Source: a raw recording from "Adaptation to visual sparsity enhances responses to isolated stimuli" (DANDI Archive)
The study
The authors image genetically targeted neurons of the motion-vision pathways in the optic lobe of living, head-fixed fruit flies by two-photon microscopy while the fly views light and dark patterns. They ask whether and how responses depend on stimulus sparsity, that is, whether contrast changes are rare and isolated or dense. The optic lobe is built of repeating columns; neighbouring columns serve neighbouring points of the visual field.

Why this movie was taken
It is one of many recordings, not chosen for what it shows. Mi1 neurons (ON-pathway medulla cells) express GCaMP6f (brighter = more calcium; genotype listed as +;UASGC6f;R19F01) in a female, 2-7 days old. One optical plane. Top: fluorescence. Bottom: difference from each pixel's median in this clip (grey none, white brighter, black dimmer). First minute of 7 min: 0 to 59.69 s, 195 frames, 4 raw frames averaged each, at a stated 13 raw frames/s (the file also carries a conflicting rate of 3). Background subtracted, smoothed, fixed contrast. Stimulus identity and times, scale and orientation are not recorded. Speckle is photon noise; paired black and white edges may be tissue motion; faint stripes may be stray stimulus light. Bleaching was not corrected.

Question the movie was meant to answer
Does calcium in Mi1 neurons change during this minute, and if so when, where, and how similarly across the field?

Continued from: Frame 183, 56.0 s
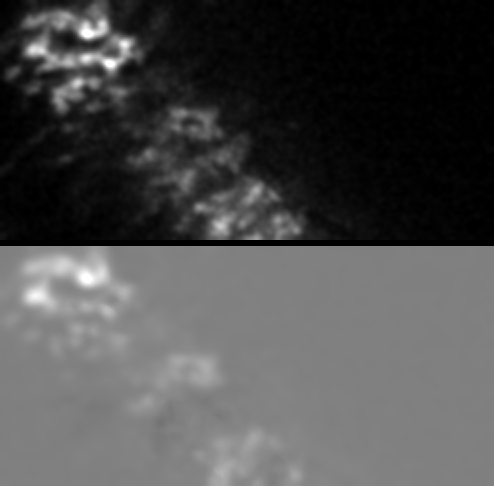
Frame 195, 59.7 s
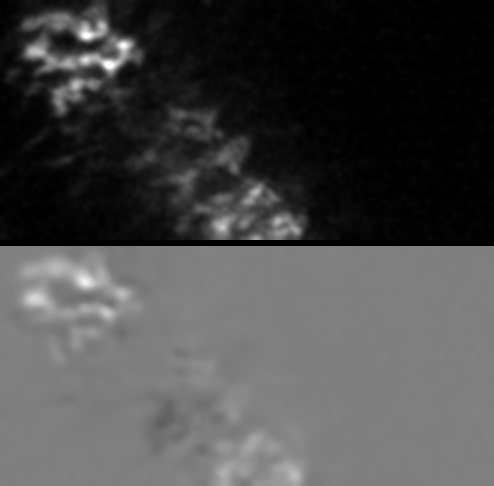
Mi1 calcium ends the clip with two separately driven groups. The far branches of the upper cluster stay 50% or more above median, weakening gradually from about 58 s, and have now been elevated for about 10 s, since the shared rise at 49.2 s. Calcium entry there probably continues under lasting or repeated release from L1 inhibition. A brief sideways jerk of the tissue at 56.9 s smears the arbors but does not outlast two frames.

The lower arbors drop below median by 56.6 s and recover toward it by 58.5 s. By 59.1 s the branches nearest the mid-band have brightened sharply in place, and by 59.7 s they have partly faded while the outermost ones gain. The same order appeared at 36.3 to 36.6 s, which modestly strengthens the idea of a bright edge crossing adjacent columns. The inner mid-band stays 25 to 35% below median beside them, so a uniform focus shift cannot explain this.

Over the minute, calcium clearly changes, both locally and in brief shared rises. From 6.8 s these come about 6 s apart and alternate in which end of the band leads. Another fly shares their times and order, so they very probably follow the stimulus, whose content remains unknown.

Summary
Mi1 neurons, one per medulla column, map visual space. In other work, brightening hyperpolarises L1 and relieves its glutamatergic inhibition of Mi1, with GABA also shaping the response (PMC6845231); Mi1 then depolarises and helps drive T4. Here, GCaMP6f shows two overlapping patterns.

Brief shared rises peak at about 0.3, 4.0, 7.1, 12.6, 19.4, 24.9, 31.1, 36.9, 43.4, 49.5 and 55.7 s, about 6 s apart from 7 s on. The field reaches about 1.4 to 2 times its median, and most of the excess is gone within about 1 s. Another Mi1 fly of the study rises at the same times in its own recording, so the stimulus, not tissue movement, very probably sets them.

Between these, neighbouring arbors follow separate time courses. The mid-band builds from about 9 to 12.6 s and stays elevated until about 25 s, long after the lower end has dropped. The main upper branch peaks near 23.1 s, lower arbors rise at 36.3 to 36.6 s, and the far upper branches stay active from 49.2 s to the end. These are probably local releases from inhibition in one or a few columns.

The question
Largely answered for when and where. Mi1 calcium changes throughout the minute. Similarity across the field is high during the shared rises and low between them: the fast part of the signal correlates at about 0.8 on average between six segments of the band, the signal outside the rises at about 0.4. Arbors changing in place beside neighbours that do not are the best evidence for local calcium: the mid-band plateau outlasts the lower response (13.8 to 20.3 s), and lower arbors brighten at 59.1 to 59.7 s beside a depressed mid-band. The frames at 12.3 and 59.7 s show nearly opposite patterns, while 30.8 s is quiet. Fine structure does not sharpen during the shared rises, so refocusing is unlikely to explain them, though small depth shifts cannot be excluded. The movie cannot say what the stimulus was or link changes to sparsity, and the conflicting frame rate leaves absolute times uncertain.

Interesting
1. The leading end of the band alternates. The upper end leads or the lower end lags at 6.8, 19.1, 31.1, 43.4 and 55.4 s, and the reverse holds at 12.6, 24.9, 36.9 and 49.2 s, by about one frame. The second fly shows the same order. Bright patterns reaching the map from alternating sides could do this. I am confident of the timing and fairly confident of the alternation, which is only about one frame long, and less so of the pattern. Stimulus logs and faster imaging would test it.

2. Some arbors stay elevated for about 10 s or more (mid-band after about 10 s, far upper branches after 49.2 s). In other work Mi1 keeps a plateau during a 5 s brightening (PMC6845231), so lasting local light is plausible; repeated local stimuli or spontaneous activity are alternatives. I am moderately sure that calcium entry persists. Recordings in darkness and under long local light steps, with and without L1 silenced, would test this.

3. Lower arbors nearest the mid-band lead the outermost ones twice (36.3 to 36.6 s and 59.1 to 59.7 s). An edge crossing adjacent columns is possible, but two events are weak evidence, so my confidence is low. Mapping each arbor's receptive field, then moving edges in opposite directions, should reverse the order if this is right.

